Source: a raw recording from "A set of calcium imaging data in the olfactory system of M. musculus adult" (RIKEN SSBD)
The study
In vivo two-photon GCaMP imaging of sensory neurons, their axon terminals in glomeruli, and mitral/tufted cells, comparing activity during nasal airflow and during odors at several dilutions.

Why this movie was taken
It is one trial of a concentration series (valeraldehyde, benzaldehyde and blank trials), here labelled benzaldehyde 1:300 (odor and dilution inferred from the file label). A living, tracheotomized mouse has GCaMP3 (brighter when calcium rises) in mitral/tufted cells; the imaged part is inferred to be dendrites in glomeruli. Artificial sniffing is inferred at one cycle per 0.6 s. Stimulus times are not recorded; odor onset near 55 s is inferred from other sampled trials of the series. Both panels show the same 509 x 24 µm strip, 0.66 µm per displayed pixel. Top: fluorescence in gray. Bottom: dF/F against the mean of 48-53 s; black no change, red +30%, yellow +80%, white +150% or more, blue -25%, cyan -50%. There are 207 frames, 0.106 s apart, each the mean of 3 scans, from 48.0 to 69.8 s of a 73 s recording. The narrow strip shows little of the surrounding tissue. dF/F is blurred (4 µm), the detector offset is not subtracted, and motion and bleaching are uncorrected.

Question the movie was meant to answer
Does mitral/tufted cell calcium change during this odor trial, and if so where along the strip, when, in which direction, and with what relation to the sniff cycle?

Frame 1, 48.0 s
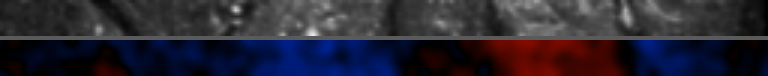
Mitral and tufted cells are the output neurons of the olfactory bulb. Each typically sends one apical dendrite into a single glomerulus, where its tuft receives glutamate from the axons of sensory neurons sharing one odorant receptor, and where periglomerular and short-axon cells shape that input by inhibition. Depolarization and spikes let calcium into the tuft, so GCaMP3 reports the summed activity of sister dendrites. Many sensory neurons also respond to airflow itself, so each artificial sniff can drive the bulb without odor. The trial asks whether dilute benzaldehyde adds to, suppresses or retimes this activity.

No odor is expected yet, but the tufts are already not uniformly at rest. One territory about 80 µm wide, a plausible glomerulus, holds calcium about 11% above its own pre-odor mean, while a similarly wide, brightly labelled territory and another just beyond the active one sit 7-9% below theirs. The steps between them fall near dark gaps in the fluorescence, probably vessels or glomerular borders, which favors separate glomerular units over tissue movement. They are probably caught at different phases of airflow-driven activity, though spontaneous bursts could look the same, and one frame cannot show a rhythm. A below-mean value here need not mean inhibition, because the reference averages over several sniffs.

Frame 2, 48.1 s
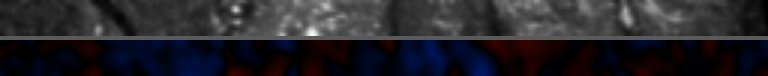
The pre-odor differences between the tuft territories largely disappear within about 0.1 s. The most active territory falls from about 11% above its mean to 2%, while the low territory and the one just beyond the active unit climb back to about their means. The tufts beside the active unit instead slip about 4% below theirs, so the change is not one shared rise or fall.

Sniff-driven tufts at different phases could do this, with sensory input starting in some as it ends in others. The quick rise fits calcium entry during spiking. The fall need not be too fast for the indicator: GCaMP3 fluorescence decays in about 0.2 s in beating cardiac myocytes [PMC4630588], and zero here is the average of an active dendrite rather than resting calcium, so the fall removes only part of the signal present. Landmarks stay in place to within about 0.1 µm, so sideways movement is a poor explanation. Recurrence at 0.6 s would support sniff coupling.

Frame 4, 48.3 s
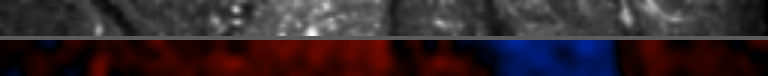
Calcium now rises and falls in different tuft territories in turn, which fits glomeruli driven by airflow at different phases of the artificial sniff. The large, brightly labelled territory climbs from its mean to about 13% above it within 0.1 s, then slips back to 9%. The tufts to its left and the narrow territory beyond it rise about 0.1 s later and more weakly, to 5-6%. The formerly active territory keeps falling, from just above its mean to about 9% below, so its decline spans several samples.

That sustained fall and the sharp steps at territory borders, with bright structures staying in place, make local calcium signals more likely than movement, although a rhythmic focus shift is not excluded. The fall probably reflects calcium clearing between bursts of sensory input; periglomerular inhibition could sharpen it but is not shown. These opposed swings cover about half a 0.6 s cycle, so repetition is still untested.

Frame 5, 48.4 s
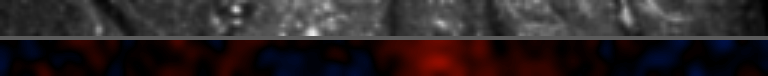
The peak of tuft calcium now lies in the narrow territory between the large, bright unit and the formerly active one, where it climbs from about 5% to 11% above its mean. The formerly active territory stops falling and recovers from about 9% below its mean to 3% above it, as expected if the next inhalation is starting to drive it, though a full 0.6 s cycle has not yet passed.

The large bright unit meanwhile drops from about 9% above its mean to just below, and the far territory also dips, falling back from 6% above. The bright unit, the narrow territory and the formerly active unit are thus reaching their peaks in turn, which a single sideways movement or brightness change would not produce. Airflow-driven input arriving with different latencies is the likelier cause. The narrow territory's rise grades toward its neighbours in this one frame, so its borders, and any small focus contribution, remain uncertain.

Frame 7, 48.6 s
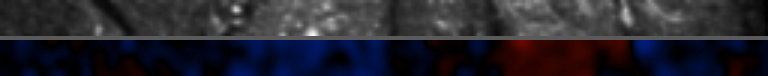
The formerly active tuft territory refills with calcium, rising from about 3% to 12% above its mean within 0.1 s, then easing to about 6%. The large bright unit and the far territory sit about 5-9% below their means, with sharp steps at the borders. This is nearly the arrangement seen at 48.0 s, now back after about 0.5-0.6 s. The return matches one artificial sniff and strengthens the case for airflow-driven sensory input reaching neighbouring glomeruli at different phases, still before odor. One repeat cannot establish a rhythm.

The narrow territory between them drops from 11% above its mean to about its mean in 0.2 s, as its drive ends while its neighbour's begins. Breathing movement is an unlikely source of this pattern, because tracheotomy separates the mouse's own breathing from nasal airflow and so breathing need not follow 0.6 s.

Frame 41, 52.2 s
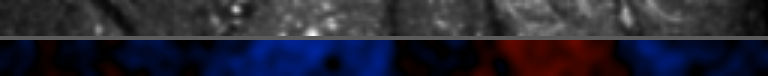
The tuft territories are driven in a fixed order by a rhythm matching the 0.6 s artificial sniff, still before any expected odor. After about six cycles the pattern is nearly the same as at 48.6 s: the formerly active unit is about 8-11% above its mean, and the large bright unit and far territory are 6-9% below theirs. Calcium peaks first in the bright unit, together with the far territory, about 0.2 s later in the narrow territory, then about 0.1 s after that in the formerly active unit, which is lowest while the bright one is high. The tufts left of the bright unit swing only weakly.

Such stable, nearly opposite phases probably reflect glomeruli differing in sensory input latency, perhaps sharpened by local inhibition. In tracheotomized rats, nasal airflow without odor likewise imposes its rhythm on mitral/tufted firing [PMC3027679]. Timing changes in steps at the territory borders while landmarks move by no more than about 0.1 µm, so calcium, not tissue movement, carries the rhythm. With no lasting rise or loss, this is the airflow baseline against which odor must be judged.

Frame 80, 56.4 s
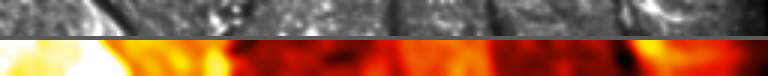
Mitral/tufted dendrites along most of the strip now respond strongly, which fits benzaldehyde activating many sensory inputs on top of the airflow rhythm. The bright unit and the tufts across the oblique gap rise first, at 55.4 s, followed within about 0.2 s by the formerly active unit, the far territory and the left territory. The narrow territory instead dips to 13% below baseline and joins only on the next sniff. A blank trial of the series also changes at about 55 s, but differently: the bright unit falls to about a third below baseline and the left rises by no more than 15%. Some glomeruli therefore sense the stimulus switch itself, while the large excitation here is probably odor.

The left territory builds over two sniffs, from 30-70% to 125-150% or more. The tufts across the gap reach 97%, then hold 65-80%. Landmarks stay put, so movement cannot explain this.

The bright unit peaks near 46% and drops to about 12%. The narrow territory peaks about 0.3 s later, near 50%, later in the sniff than its 0.2 s delay before odor. The formerly active unit is already falling, from 52% to 17%, and the far territory peaks at 45-53%. No territory shows lasting net suppression.

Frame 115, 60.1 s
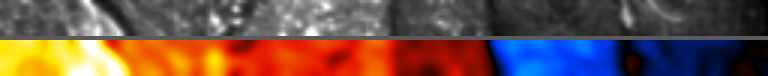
Mitral/tufted cells have moved from a near strip-wide onset response to a split one, with excitation sustained on one side and suppression on the other. The formerly active unit gives a second, smaller peak of about 22% at 56.8 s, crosses baseline at about 57.3 s and settles 25-30% below it from about 59 s, well under its pre-odor troughs of about 12%. The far territory falls from 25-55% above baseline to 6-11% below. Both lose most of their sniff swing while the oval landmark between them stays within about 6% of baseline, so movement or bleaching is unlikely. Their airflow drive has probably been cut. Reduced glutamate input accompanies nearly all such calcium suppression in other mice [PMC8059884], which favors adapted or presynaptically inhibited sensory input over inhibition of the dendrite alone. At 1:8100 the same formerly active unit is excited to at least 150%, so it is probably a sensitive benzaldehyde glomerulus that fails at high concentration; rising interglomerular inhibition is one proposed cause for such units [PMC11908152].

The left territory peaks near 57 s, then its outer part sinks to 70-110% with strong sniff swings, while dendrites beside the gap hold 130-140%. The tufts across the gap cycle between about 35 and 65%, and the bright unit between 5 and 40%. The narrow territory peaks near 37%, consistently about 0.3 s after the bright unit instead of 0.2 s, so odor has delayed it within the sniff.

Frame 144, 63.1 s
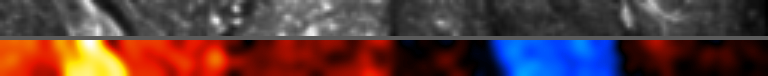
The mitral/tufted response breaks off abruptly at about 61.3-61.8 s, probably because the odor ends. Within two sniffs the bright unit's average falls from about 21% to 2-4% above baseline, and the far territory steps from 8% below baseline to about 5-10% above before resuming weak swings in step with the bright unit. Other trials of the series, including the blank, also switch at about this time, so a stimulus of roughly 6 s is likelier than adaptation, although its end is not recorded. The far territory's quick release suggests its suppression needed ongoing odor.

The bright unit now cycles from about 12% below baseline to 15% above, near its pre-odor range. The narrow territory first peaks higher, at 44%, then fades to about 10-25%, and its delay behind the bright unit shortens back to about 0.2 s. The odor-time delay was therefore reversible.

The formerly active unit remains flat, about 29% below baseline. Its suppression outlasts the switch that freed the far territory, which fits lasting input adaptation or slow presynaptic inhibition better than ongoing lateral inhibition alone. The outer left territory has fallen to about 40%, while dendrites beside the oblique gap hold about 95-120% and tufts across it 20-40%, so the left side probably contains differently driven glomeruli.

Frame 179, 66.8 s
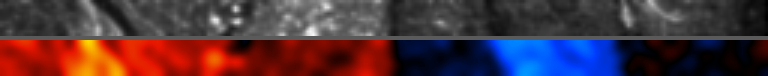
Mitral/tufted excitation that outlasts the probable odor end is now fading in some territories only. Dendrites beside the oblique gap have fallen from about 105% to 55-80%, while the outer left territory has barely changed, at about 25-40%, and the tufts across the gap ease to 10-30%. Prolonged input could sustain this: glutamate release onto mitral/tufted dendrites can return slowly to baseline after an odor ends [PMC8059884], though lingering odor is also possible.

The left dendrites now swing clearly with the sniff and are highest when the tufts across the gap are lowest. The gap therefore probably separates glomeruli with opposite sniff phases. The bright unit swings from about 8% below to 19% above baseline, with weak swings of the far territory roughly in step.

The formerly active unit stays nearly flat, 26-29% below baseline. Neighbours near baseline and a steady oval landmark argue against bleaching or movement. Lasting input adaptation or slow inhibition probably holds its airflow drive down.

The narrow territory now peaks at only about 3-6% and dips to 11% below. It still follows each sniff about 0.2 s after the bright unit, so its mean has sunk a few percent below baseline without losing the rhythm, suggesting delayed suppression or adaptation.

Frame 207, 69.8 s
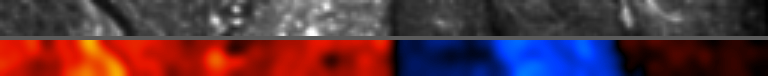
The mitral/tufted response has settled into a patterned, nearly steady state, about 8 s after the probable end of odor. Dendrites beside the oblique gap still cycle at about 50-80% above baseline, almost as at 66.8 s, while tufts across the gap swing between about 10% and 30% in the opposite phase. Their raised calcium may reflect slowly clearing odor or persistent input.

The bright unit falls from about 20% above baseline to 5% below and refills within one 0.6 s sniff, with weak far-territory swings in step. The airflow rhythm is intact. The formerly active unit is still 23-27% below baseline, but it has crept up by about 4 points since 66 s, and a tiny 0.6 s swing of about 1% has returned near its old phase. Its airflow input is probably just beginning to recover. The narrow territory remains mostly below baseline, between about -3% and -13%, still with a small sniff swing. That supports delayed suppression or input adaptation, which these data cannot separate.

Overall, calcium changes in both directions, by territory, on top of sniff coupling. The blank trial lacks the large left excitation and the loss in the formerly active unit, which makes benzaldehyde the likely cause of those two.

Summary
Mitral/tufted dendrites collect sensory-neuron input in glomeruli, shaped by local inhibition, and GCaMP3 reports their calcium. From 48 to about 55 s, neighbouring territories, probably glomeruli, cycled every 0.6 s in a fixed order: the bright unit with the far territory, the narrow territory 0.2 s later, the formerly active unit 0.3 s later, with swings of about ±10% or less. Airflow alone probably drove this. At about 55.4 s calcium rose along most of the strip, building over two sniffs on the left to at least 150% above baseline beside the oblique gap; the narrow territory dipped first and joined a sniff later.

By 59-60 s the response had split. The left side stayed excited, while the formerly active unit was flat at 25-30% below baseline and the far territory was mildly suppressed. At about 61.3-61.8 s the bright unit dropped back and the far territory was released, probably because odor ended. After that, excitation on the left faded slowly and only in part. By 69.8 s the left was still raised, the narrow territory had sunk just below baseline, and the formerly active unit was still suppressed but starting to creep up.

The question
Mostly answered. Calcium clearly changes, in both directions and by territory. The left side rises from about 55.5 s and stays raised (56.4-69.8 s). The bright unit rises by about 20% on average, then returns to near its pre-odor range by about 62 s. The formerly active unit rises to 58%, then stays suppressed (from about 58 s). The far territory is suppressed by 6-11% until about 61.3 s, and the narrow one is excited until about 63 s, then falls slightly below baseline. Relation to the sniff: the bright unit and the tufts across the gap keep their phase. The narrow territory peaks 0.32 s after the bright unit during odor, against 0.19 s before and 0.17 s after. The left, almost unmodulated before odor, swings with it about half a cycle behind the bright unit. The formerly active unit loses its rhythm. Landmarks steady to within a few tenths of a micrometre and opposite changes in neighbours argue against movement or bleaching.

A blank trial also changes at about 55 and 61 s: the bright unit falls by about a third, the far territory rises by about 10%, and the left rises by no more than 15%. The switch itself thus reaches some glomeruli, and small changes in the bright and far units cannot be credited to odor alone. The large left excitation and the loss in the formerly active unit are absent there, so benzaldehyde is their probable cause, from single trials with inferred timing.

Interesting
1. The left territory shows almost no rhythm before odor (about 1%) but swings of about 30 points during it in the outer part, which is mostly below the display limit by then. Odor may lift sniff-timed input above threshold, with a latency about half a cycle later than that of its neighbours. The swings and their phase are clear; the mechanism is a guess. Different sniff rates and glutamate imaging would test it.

2. The formerly active unit loses its airflow rhythm and stays low for more than 10 s, past the probable odor end, yet at 1:8100 it is strongly excited for the rest of the recording. It is probably a sensitive benzaldehyde glomerulus that fails at high concentration, through adapted sensory neurons or inhibition of their terminals. Related work finds falling responses at high concentration commonest in sensitive glomeruli [PMC11908152] and suppressed calcium nearly always paired with reduced glutamate [PMC8059884]. I am confident of the sign change, not its cause; single trials and variable airflow drive between trials limit it. Imaging sensory terminals across dilutions, with and without GABA-B blockade, could separate these.

3. The far territory is freed within about one sniff of the probable odor end, while the formerly active unit is not and the narrow one sinks only afterwards. Suppression therefore has glomerulus-specific timing and probably more than one source. I am moderately sure, from one trial. Repeats, longer recordings and silencing of short-axon cells would test it.

